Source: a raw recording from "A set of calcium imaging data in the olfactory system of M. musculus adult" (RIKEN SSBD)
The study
The authors use in vivo two-photon GCaMP imaging in adult mice to record several stages of the olfactory system (sensory neurons, their axon terminals in olfactory bulb glomeruli, and mitral/tufted cells), comparing activity during nasal airflow and during odors.

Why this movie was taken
It is one of repeated trials at several airflow rates in the same field. This is field posterior4, rate 300 (probably mL/min), trial 4. It shows mitral/tufted cell dendrites in glomeruli of the olfactory bulb in a living mouse. GCaMP (variant and mouse line not recorded) brightens when calcium rises. Both panels show the same 509 x 509 µm field, 1.99 µm per pixel. Left: fluorescence in gray, fixed contrast, lightly smoothed. Right: dF/F against the mean of 0-9 s, blurred by 4 µm; black no change, red +30%, yellow +80%, white +150% or more, blue -25%, cyan -50%. There are 104 frames, 0.429 s apart (3-frame running mean), from 0.0 to 44.2 s of a 45 s recording. Airflow times are not recorded; onset near 13 s is only inferred from other sampled trials. Motion, bleaching and detector offset are not corrected. Single sniffs cannot be resolved; fast flicker or banding may be aliasing.

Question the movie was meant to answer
Does calcium in mitral/tufted dendrites change during nasal airflow, and if so where, when and in which direction?

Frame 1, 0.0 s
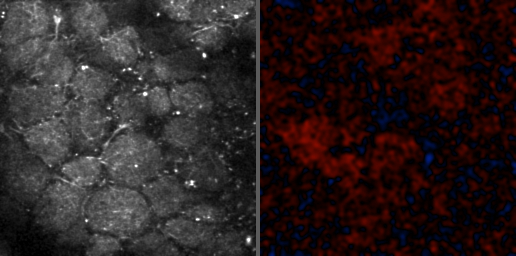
Mitral and tufted cells, the output neurons of the olfactory bulb, each send a primary dendrite into a glomerulus and branch there into a tuft. The packed tufts form the rounded, finely fibrous territories seen here, many roughly 60-120 µm across. Bright strands running between or into them are probably dendritic shafts, and the dim borders probably hold unlabelled juxtaglomerular cells. Sensory axons expressing the same odorant receptor converge on a glomerulus and release glutamate onto the tufts. Local interneurons inhibit both the axon terminals and the tufts, so dendritic calcium reflects the balance of excitation and inhibition. In other work, sensory neurons fire at rest and respond to moving air, to a degree that differs between glomeruli (PMC13116878), so flow without added odor could raise calcium in some glomeruli and lower it in others.

The network is in its pre-stimulus period, if airflow does start near 13 s. GCaMP calcium is close to baseline: the field as a whole sits only about 2-3% above its 0-9 s mean, and a few left and central glomeruli about 5-10%. Repeat recordings of this field at the same airflow rate also open with a small field-wide excess, so much of it is probably a start-of-scan effect. The patchier part may be spontaneous or breathing-driven input shared by a glomerulus's tufts. This frame is itself part of the baseline, so it cannot show an airflow response.

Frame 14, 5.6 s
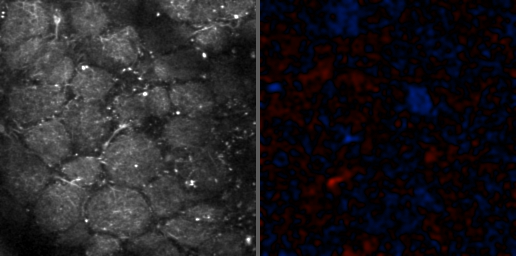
Individual glomeruli are active at different moments before the inferred airflow, each rising and falling largely as a unit. The small field-wide elevation at the start is gone by 0.9 s. That is too fast for ordinary gradual bleaching, and repeat recordings begin the same way, so a start-of-scan effect fits best.

One small glomerulus right of the field's centre then brightens on its own at 0.9-1.7 s, by about 18% at its peak. It drops below its mean by 2.6 s and is still about 8% low at 5.6 s, while its larger neighbour barely changes. Tufts in one glomerulus share sensory input and are coupled to each other, so a spontaneous or breath-driven burst probably recruits them together. The later dip may be inhibition, or simply rest, because the 0-9 s mean includes the burst.

A thin strand beside the small oval glomerulus brightens from 3.9 to 5.6 s, to about 13% above its mean. Another strand dims at the same time, but the tissue moves sideways by less than 0.2 µm, so calcium in one dendritic shaft is likelier than movement; a slight change in depth is not excluded.

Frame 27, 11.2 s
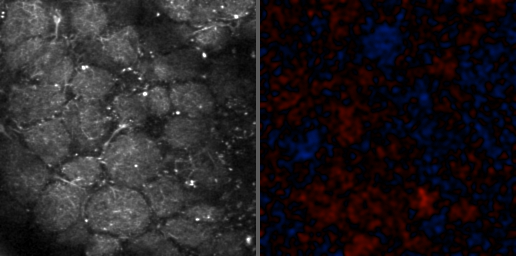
Mitral/tufted tufts are still fluctuating glomerulus by glomerulus before the inferred airflow onset, and calcium goes up in some while it goes down in others. The small glomerulus that was low at 5.6 s is back near its mean by 6.4 s. The small oval glomerulus then dips slightly by about 7.3 s, and the strand along its edge is also low at 8.6-9.4 s. This shared drop makes calcium in a shaft serving that tuft somewhat more likely.

From 8.6 s several lower glomeruli rise modestly. The large central one brightens across its whole outline by about 6% at 9.9-10.3 s and is back near its mean by 11.2 s. The glomerulus between it and the bottom row rises further, to about 12% at 10.3 s, and stays raised in only part of its territory, perhaps because a subset of its dendrites is active. Meanwhile an upper glomerulus sinks from 8.6 s, and a left one from 10.3 s, each by only 4-5%.

Opposite signs in separate glomeruli argue against bleaching alone. Breath-driven input to some, with interneuron inhibition or falling drive in others, is plausible. Any airflow response must exceed these swings, which reach about 10-20% at most.

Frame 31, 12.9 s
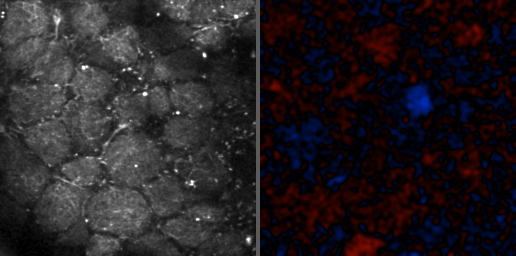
Single glomeruli are still changing independently, and two now swing in opposite directions. The small glomerulus right of centre, which burst early and then went quiet, loses calcium again. It starts to dip by 11.6 s and deepens across its whole outline to about 13% below its mean by 12.9 s, while its larger neighbour hardly changes. The upper glomerulus does the reverse: low until 11.6 s, it recovers through 12.0-12.4 s and is about 7% above its mean at 12.9 s.

The gradual, glomerulus-wide fall fits tufts losing a shared tonic drive, with calcium clearance and GCaMP decay setting the pace, or interneurons inhibiting them together. A focus shift or bleaching should also affect the neighbours. The upper recovery may be returning input or release from inhibition.

The bottom-edge glomerulus stays elevated at about 10%, so its drive seems more sustained. Both swings began before 13 s and this period looks different in each repeat recording of the field, so they are probably ongoing activity and not an early airflow effect.

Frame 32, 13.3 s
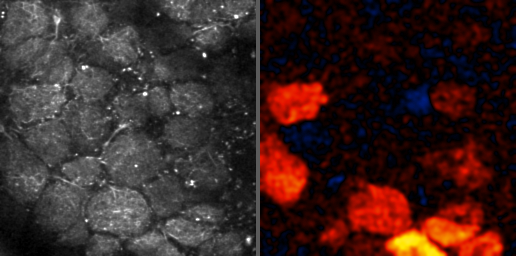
A selective set of glomeruli is now excited almost together, as expected if airflow has begun. Between 12.9 and 13.3 s, tuft calcium rises in two left-side glomeruli, the large lower one and a cluster at the lower right, mostly by about 20-45%, and near 70% in one bottom-edge glomerulus. The small glomerulus's larger neighbour rises by about 10%. The synchrony across distant glomeruli points to a common trigger, and repeat recordings of the field show the same set rising at the same moment, so this is very unlikely to be spontaneous.

Each rise fills a glomerulus and stops at its border, while the large central glomerulus and others stay near their mean, so movement is an unlikely cause. Receptor-matched axons probably drive their shared tufts, with differing sensitivity to air force or trace odor setting which glomeruli respond.

The bottom-edge glomerulus that was already elevated slips only slightly, staying roughly 5-10% up as its right-hand neighbour surges, so no exchange between the two is evident yet. The small glomerulus right of centre and the left one between two responders remain low, but their dips came first, so they are not clear airflow-evoked inhibition.

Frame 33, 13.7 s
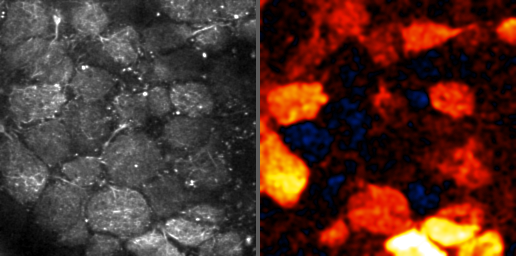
Mitral/tufted excitation is both strengthening and spreading to more glomeruli. Tufts that rose first climb further: the brightest bottom-edge glomerulus reaches about 125-135%, its lower-right neighbour about 100% and the lower-left one nearly 80%, while the large lower one gains little. A triangular upper-right glomerulus, one at the top right edge and, more weakly, several upper ones now join, and the larger neighbour of the small glomerulus triples its earlier slight rise to about 33%. Weaker or later receptor input could explain this second group, though frame averaging blurs exact latencies.

The triangular tuft brightens together with a tapering strand at its edge, probably a primary dendrite, which suggests calcium entry in the shaft too, perhaps from spikes.

Suppression is only beginning: a patch beside the large lower responder falls about 4% below its mean, while the left glomerulus between two strong responders stays about 4% low, hardly changed. Airflow-linked lateral inhibition is possible but not yet separable from the earlier swings. The small glomerulus right of centre is recovering from its dip, which therefore still looks pre-existing.

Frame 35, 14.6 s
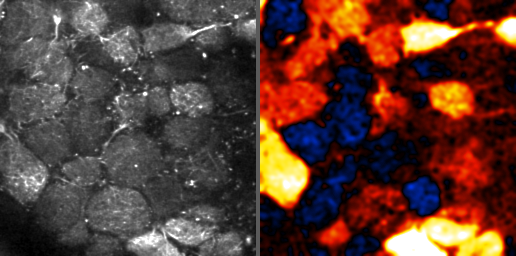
Mitral/tufted tufts are now splitting into sustained excitation, brief excitation and suppression. The triangular upper-right glomerulus and its top-edge neighbour climb to about 130-150%, the lower-left responder holds near 115%, and the lower-right ones stay near or just past their peaks. The second wave also peaks, with the small glomerulus's larger neighbour and an upper glomerulus near 60%. The triangular tuft's strand brightens farther along its length, strengthening the case for calcium entry in a dendritic shaft.

Two early responders give way: the large lower glomerulus and the upper of the left-side pair hold through 14.2 s, then fall by about half by 14.6 s. Fading receptor drive or delayed inhibition could end their responses while others keep rising.

Calcium also falls by about 5-10% in a growing group of glomeruli, including the left-of-centre column, the lower-left neighbour of the large responder and the top-left corner. The patch on that responder's right becomes a whole suppressed glomerulus. Because these falls follow the excitation, interneuron-mediated lateral inhibition is plausible, although reduced tonic input would look similar. The small glomerulus right of centre instead recovers to its mean, supporting an unrelated earlier dip.

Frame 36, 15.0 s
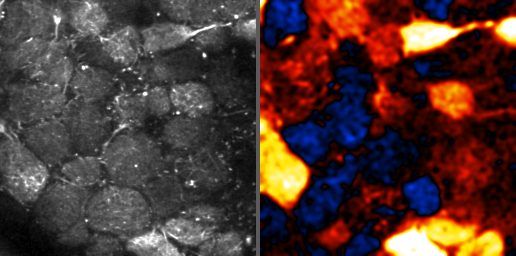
The weaker mitral/tufted responses are now ending while the strongest persist, so the glomeruli differ in response duration as well as amplitude. The upper of the left-side pair loses most of its remaining elevation, from roughly 30% to near 10%, and the glomerulus above it fades alongside. The large lower responder continues down almost to its mean. By contrast, the triangular upper-right glomerulus, its top-edge neighbour and the brightest bottom-edge tuft stay near their peaks, and the lower-left one slips only slightly.

As the left tufts fade, a near-uniform rise breaks into thin, patchy remnants. A few dendrites may keep calcium longer than the rest of the tuft, although low signal makes this uncertain.

The left-of-centre suppressed column persists and deepens slightly, and more of the large central glomerulus falls below its mean. Continuing lateral inhibition could both hold these tufts down and shorten the weak responses, but adapting receptor input plus calcium clearance would also explain the fading.

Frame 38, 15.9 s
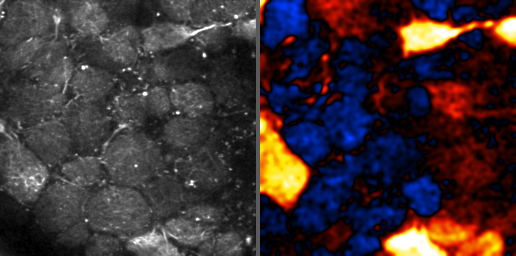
Calcium in the weak and brief mitral/tufted responders is now passing from excitation into undershoot, so suppression reaches tufts that were recently active. The upper of the left-side pair fades to its mean by 15.4 s, and much of its territory is below it by 15.9 s. The large lower responder also drops below its mean in its lower part, while the upper glomeruli and the small glomerulus's larger neighbour lose much of their remaining rise. GCaMP decay alone should stop at baseline, so delayed inhibition or loss of tonic sensory drive is more likely. The brightest fixed puncta hold their intensity, so a focus change contributes little.

The small glomerulus right of centre dips again, to about 8% below its mean. Its earlier dips were spontaneous, but repeat recordings at this airflow rate show the same fall now, so this one is probably part of the evoked response. The triangular tuft, its top-edge neighbour, the lower-left tuft and the brightest bottom-edge one stay strongly active, though the other lower-right responders decline. Drive probably still outweighs inhibition there.

Thin strands on the left remain raised while the tufts around them fall. They light up at the same place and time in the repeats, and the tissue has moved sideways by only about 0.2 µm, so lingering calcium in dendritic shafts is likelier than movement.

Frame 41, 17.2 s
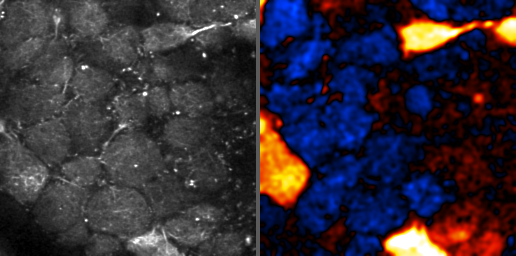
The mitral/tufted network is settling into a few strongly driven glomeruli amid broad, shallow suppression. The larger neighbour of the small glomerulus loses its last 20% of elevation by 16.7 s, and the top-edge upper tuft also fades to near its mean. The glomerulus just left of the triangular tuft drops below its mean by 16.3 s and stays there, while the large lower responder's undershoot now fills most of its outline.

Suppression is spreading more than deepening, with most suppressed glomeruli only about 8-13% low and the top-left one about 18%. Glomeruli have ongoing activity at rest that sensory input maintains (PMC13116878), so tufts may be able to lose only that calcium. In other work with odors, suppressed mitral/tufted calcium nearly always came with less glutamate arriving (PMC8059884), which makes withdrawal of input at least as likely here as direct inhibition. The small glomerulus stays low within its own border while tissue beside it is near its mean, so a focus shift alone fits poorly.

The brightest bottom-edge tuft does not decline and the triangular one and its top-edge neighbour lose only about a tenth. The lower-left tuft falls from about 95% to 70% and the other lower-right responders fall further, suggesting that receptor drive adapts at different rates across glomeruli.

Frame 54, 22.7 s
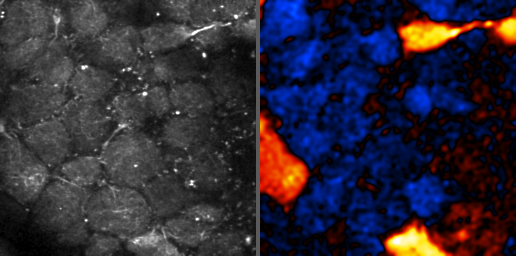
Mitral/tufted cells have entered a slow, sustained phase: a few glomeruli remain excited but decline gradually, while suppression persists and mostly deepens around them. Over 5.5 s all four main responders lose about a third of their rise: the lower-left tuft falls from about 70% to 45%, the brightest bottom-edge one from about 135% to 90%, the triangular one from 110% to 75% and its top-edge neighbour from 130% to about 90%. GCaMP normally decays over about a second or less, so continuing calcium entry must hold these tufts up. Airflow has probably not stopped, and receptor adaptation or growing inhibition could cause the slow sag.

The other lower-right responders fade to weak, patchy activity by about 21 s. Suppression eases only briefly in the large lower responder, near 20-21 s. It deepens in the small glomerulus, to about 18%, in the one beside the large responder and in the one left of the triangular tuft, and it takes in most of the small glomerulus's larger neighbour. Tissue toward the right stays near its mean, so uniform bleaching or a field-wide focus change cannot explain the pattern.

The left-side strand that outlasted its surroundings fades by about 19-20 s. Calcium may finally have cleared from that shaft.

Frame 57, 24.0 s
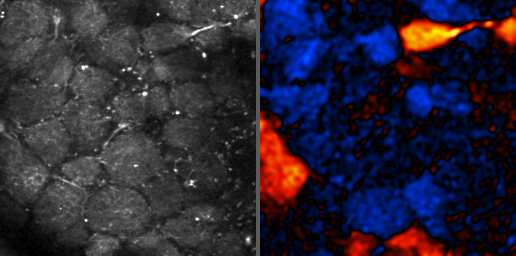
The mitral/tufted network is probably starting to switch off its airflow response, about 10 s after onset. The brightest bottom-edge glomerulus holds near 80-90% until 23.2 s, then drops to about 20% by 24.0 s. That is far steeper than its earlier sag and about as fast as calcium clearance and GCaMP decay allow, suggesting its sensory drive was withdrawn rather than slowly adapting. Repeat recordings at this rate show the same collapse at the same time, as expected if airflow ended. The lower-right responders also return near their mean, and the top-edge tuft loses about a third.

As the bottom-edge tuft falls, its left-hand neighbour rises to about 20%. Release from inhibition by that tuft seems unlikely, because in a recording at a lower airflow rate the bright tuft fell silent some 6 s earlier and the neighbour still rose only now. Both probably follow the change in airflow through separate inputs. Suppression also eases in the left-of-centre column and the lower-left neighbour of the large responder, but deepens across the large lower responder itself.

The triangular and lower-left tufts decline only modestly; lingering receptor drive could sustain them. A weak patch beneath the triangular tuft appears only at 24.0 s.

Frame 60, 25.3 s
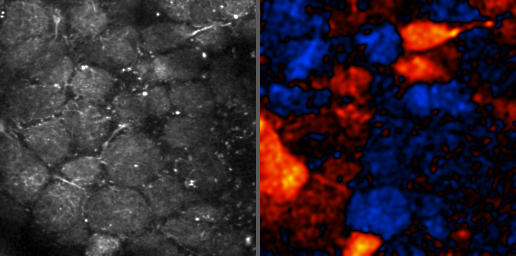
Mitral/tufted cells now show what looks like an off-response: as the driven tufts switch off, previously suppressed glomeruli rise above their baseline. The brightest bottom-edge tuft finishes falling to its mean by 24.9 s, and the top-edge tuft drops steeply to about 15%. Over the same second, the bottom-edge tuft's left neighbour climbs to about 55%. The left-of-centre column passes from suppression to about 15-20% above its mean, while the small oval glomerulus and the large responder's lower-left neighbour rise by about 10%. The weak patch beneath the triangular tuft becomes a glomerulus at about 35-40%.

The overshoot suggests more than fading inhibition: probably post-inhibitory rebound in the tufts, or returning breath-driven input acting on disinhibited cells. Rises confined to particular glomeruli fit poorly with movement or bleaching.

Rebound is selective, because the large lower responder, the small glomerulus and its larger neighbour stay 10-17% below their means. The triangular tuft has declined to about 40% and the lower-left one holds near 45%, so excitation outlasts the probable airflow offset there, or their input has not ended. The outer part of the strand beside the triangular tuft falls with the top-edge tuft, so the shaft may serve that one.

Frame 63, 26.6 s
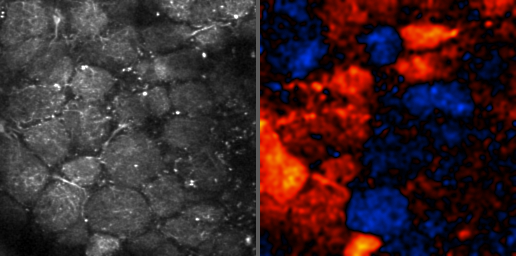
Mitral/tufted off-excitation is spreading through the left half of the field, so more tufts pass from suppression to above their baseline. The left-of-centre column strengthens to about 20-30%. The small oval glomerulus and the large responder's lower-left neighbour climb to just under 20%, and the left-side territory below the column's level to about 10%, where it levels off from 26.2 s. A left-side glomerulus still suppressed at 25.3 s passes its mean and is nearly 10% above it.

The bottom-edge tuft's left neighbour has stayed at 55-60% since 25.3 s. A single rebound burst should already be fading, so resumed breath-driven input to disinhibited tufts now seems somewhat likelier, though prolonged rebound remains possible.

The strand beside the oval glomerulus brightens along with the tufts on both sides, to about 30%, which favours calcium entry in a dendritic shaft over movement. The triangular tuft levels off near 40% and the lower-left one holds near 45%, so some drive or slow clearance sustains them. The large lower responder, the small glomerulus and its larger neighbour stay suppressed, so recovery is set glomerulus by glomerulus.

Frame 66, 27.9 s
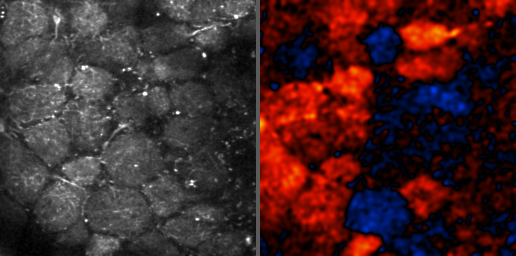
Mitral/tufted off-excitation is still recruiting new glomeruli while its earliest participant begins to wane, so these tufts recover in a staggered sequence. The left-side glomerulus that had just passed its mean climbs to about 25% between 27.0 and 27.9 s and fills most of its outline. The glomerulus to the right of the large lower responder, suppressed during the probable airflow, also rises to about 15%, and an upper glomerulus reaches about 25%. The top-left glomerulus crosses to slightly above its mean, and suppression becomes shallower in the territory below it and in the small glomerulus.

Meanwhile the bottom-edge tuft's left neighbour falls from about 55% to under 40%, so its off-response was prolonged but transient. The lower-left tuft now sags as well, from about 45% to 30%, consistent with its drive fading. Recruitment some 4 s after the probable offset fits poorly with one synchronous rebound burst. Inhibition lifting at different times, or sensory input recovering at different rates, is more likely.

The large lower responder and the glomerulus left of the triangular tuft stay about 8-9% below their means within their borders, so a field-wide drift cannot explain the rises.

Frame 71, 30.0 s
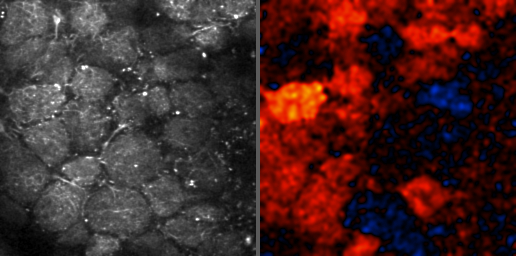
Mitral/tufted off-excitation is shifting between glomeruli: one left-side tuft surges while other late activity wanes. That tuft, beside the top of the left-of-centre column, climbs from about 25% at 27.9 s to about 45% by 29.6 s, then levels off. The rise fills its outline, while the glomerulus directly below stays weakly raised. A climb over more than a second, this late, suggests renewed sensory or breath-driven input, perhaps amplified by coupling among its tufts, rather than rebound from one shared offset. It recurs at the same time in repeat recordings at this airflow rate, so spontaneous activity is unlikely.

The lower-left and triangular tufts fall to about 20-30%, and the patch below the triangular tuft fades too. The triangular tuft's neighbour across the strand instead doubles to nearly 30%, so local drive seems to differ between them.

Suppression becomes shallower and patchier in the large lower responder and left of the triangular tuft, consistent with inhibition lifting or tonic input returning. The small glomerulus is almost back to its mean, but its larger neighbour stays about 8% low, and the formerly brightest bottom-edge tuft remains about 5% below its mean, so recovery is uneven.

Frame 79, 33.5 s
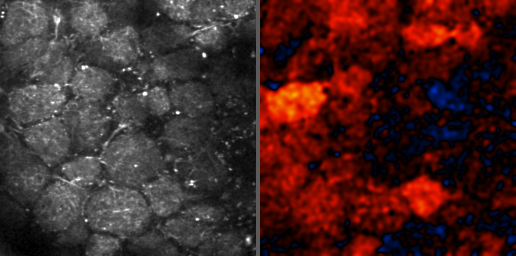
Mitral/tufted cells in the large lower responder are finally escaping suppression, about 8 s after the probable airflow offset. Its calcium climbs through its mean at about 31 s and averages about 13% above it by 33.5 s. Thin strands crossing this glomerulus rise first, by 31.3 s. They may be dendrites regaining calcium ahead of the finer tuft, though slight movement could also brighten them. So late and gradual a recovery suggests returning sensory drive or slowly lifting inhibition more than rebound, and its recurrence in repeat recordings at this rate ties it to the stimulus.

The glomerulus to its right strengthens from about 20% to 30%. Its edge leads and its dim centre fills in by about 32-33 s, perhaps because its dendrites are recruited unevenly. The glomerulus left of the triangular tuft recovers to about 10% above its mean.

The strong left-side tuft holds at 43-49%, so continuing input probably sustains it. The oval glomerulus and left-of-centre column ease. The small glomerulus is now slightly above its mean, while its larger neighbour remains about 5% low and the tissue below the large responder has only just reached its mean, so no uniform drift explains these changes.

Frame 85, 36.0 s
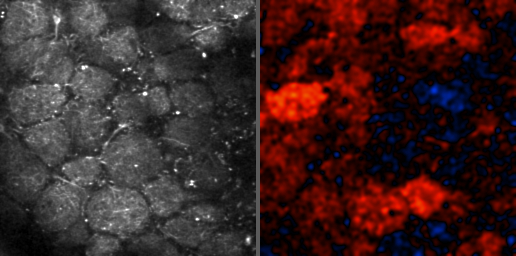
Mitral/tufted late activity is now waning across most of the field, and the large lower responder is the exception. It keeps gaining calcium, from about 13% to 17% above its mean, and its early strand-like pattern gives way to a patchy rise across most of the tuft. Its right-hand neighbour slips from about 29% to 25%. So slow a recruitment, some 12 s after the probable offset, fits returning sensory drive better than rebound.

The strong left-side tuft sags from about 43% to 32%. The lower-left tuft and the bottom-edge left neighbour fade to about 10-13%, and the large responder's lower-left neighbour falls from 18% to 11%. Adapting input or renewed inhibition could explain these losses, while opposite trends in adjacent glomeruli argue against a common drift.

The small glomerulus stays about 7% above its mean until 34.3 s, then dips to about 4% below it at 35.2 s, resembling its pre-airflow fluctuations. Its larger neighbour stays about 6% low. The large central glomerulus is within about 2% of its mean, so it has recovered, and an upper-left patch loses its suppression.

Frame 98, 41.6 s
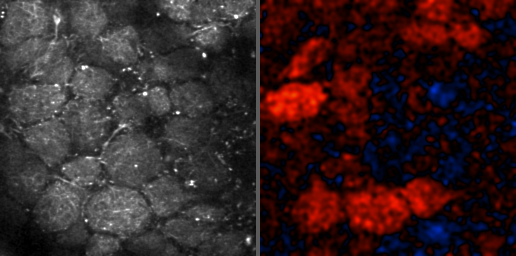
Mitral/tufted activity is still passing between glomeruli along the lower row, though the changes are now small. The right-hand neighbour stands near 27% at about 37 s, then eases to under 20%. The large lower responder levels off at 20-23% from 37 to 41 s, then sags slightly, while its lower-left neighbour climbs from about 11% to 19% by 39.9 s and holds. The oval glomerulus rises weakly to about 12% at 39-40 s and is already fading. Lateral excitation between glomeruli could produce this order, but separate receptor inputs recovering at different rates are simpler. Repeat recordings share the large responder's plateau but differ in its lower-left neighbour, which argues against a fixed spread from one to the next.

The strong left-side tuft drops from about 32% to 26% by 39.9 s and then holds, so some input probably remains. The elongated glomerulus above it gains to about 15-20%, and the pair beside the upper-right strand fades and partly returns.

The small glomerulus fluctuates between about -3% and +8%. Its larger neighbour and the tissue at the lower right stay about 3-5% low and the central glomerulus about 1%. Such small late losses may be lasting inhibition, though bleaching could contribute.

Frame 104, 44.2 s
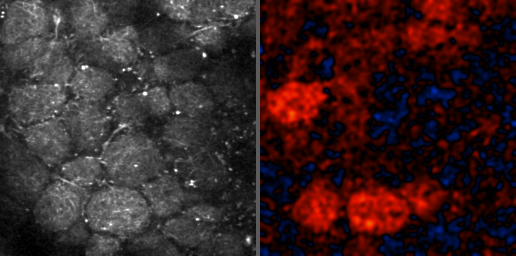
The mitral/tufted network ends the recording without returning to its baseline pattern, about 20 s after the probable offset. The large lower responder regains calcium from 43.3 s, from about 18% to 22%, and its lower-left neighbour rises alongside it to about 22%. The right-hand neighbour holds near 17%, only growing patchier, so there is no sign that one suppresses the other. The strong left-side tuft holds at 26-29%, whereas the elongated glomerulus above it fades to under 10%, so sustained input seems confined to particular glomeruli.

The central glomerulus and the small glomerulus's larger neighbour return to their means by 43.3 s. That recovery argues against bleaching as the cause of their late losses. The small glomerulus drops back to about its mean, resembling its ongoing fluctuations.

Overall, calcium changed in both directions around the inferred airflow: rapid, selective excitation, then wider suppression and staggered off-excitation. Repeat recordings at the same rate show nearly the same sequence, so most of it is evoked, including the late redistribution. The pre-airflow swings differ between repeats and are ongoing activity. The unrecorded airflow times and small amplitudes still leave the weakest late changes uncertain.

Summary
Mitral and tufted cell tufts receive olfactory input within glomeruli, while local interneurons can inhibit them and their sensory axon terminals. Their dendritic GCaMP signal therefore reflects a balance of excitation and inhibition. From 0 to 12.9 s, individual glomeruli fluctuated independently, within about 20%. Between 12.9 and 13.3 s, several distant glomeruli were excited together, and others joined by 13.7 s. The strongest reached about 150%. From 14.6 s, weaker responses ended and some passed below baseline. By 17-23 s, four strongly driven glomeruli remained amid broad, shallow suppression, mostly 8-19% deep.

Excitation collapsed in the brightest bottom-edge tuft between 23.2 and 24.9 s, and in the top-edge tuft with it, probably because airflow stopped, while the triangular and lower-left tufts faded more slowly. Several suppressed glomeruli then rose above baseline at 24-28 s, by about 10-60%. Others recovered later, including the large lower responder, which crossed its mean at about 31 s. At 44.2 s the network still differed from baseline, with a few lower-row and left-side glomeruli raised by about 15-25%.

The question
The movie answers most of it. Calcium clearly changes in both directions around the inferred airflow, glomerulus by glomerulus. Excitation comes first on the left, along the bottom and at the upper right (13.3-14.6 s; see 13.7 s). Suppression emerges mainly from 13.7-14.6 s and is widespread at 22.7 s. The 27.9 s frame shows selective off-excitation beside glomeruli that are still suppressed. Synchronous onset, sharp glomerular borders, sideways drift of only about 0.6 µm and steady bright puncta support neural responses over movement or bleaching. Three other trials at this rate give nearly the same maps and timing from onset to offset (map correlation about 0.99) and much the same late pattern (about 0.8), whereas activity before onset hardly correlates between trials. A trial at rate 50 shares the onset but has a different sustained pattern.

However, airflow times are unrecorded, so the causal link is inferred from timing. The weakest changes overlap spontaneous swings. The movie also cannot separate airflow force from trace odor or altered breathing, nor inhibition from lost sensory drive; in other work with odors, suppressed mitral/tufted calcium usually came with reduced glutamate input (PMC8059884).

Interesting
First, the large lower glomerulus and the upper left-side responder were excited, then suppressed, then raised again late. Inhibition or lost tonic drive followed by returning input could produce this sequence. I am confident of the sequence, which the repeats at this rate share, but not of its cause. Timed airflow, sniff recording, imaging of glutamate or axon terminals, and local GABA receptor block would test it.

Second, as the brightest bottom-edge tuft switched off near 24 s, its suppressed left neighbour rose to nearly 60%. This looks like release from lateral inhibition, but at rate 50 the bright tuft was silent by about 17-18 s and the neighbour still rose only at about 24 s. A shared off-signal acting through separate inputs is therefore likelier, with moderate confidence because only one such trial was compared. Ending the airflow at different times, or silencing the bright glomerulus alone, would test it.

Third, the strand beside the triangular tuft brightened with it and was prominent at 22.7 s, nearly reaching the active top-edge tuft; its outer part then fell steeply with that tuft while the triangular one stayed near 40%. It may be a primary dendrite carrying spike-evoked calcium. I am moderately sure that the signal is biological, but unsure which tuft the strand serves. Sparse labelling, volumetric imaging and patch recording would show this.

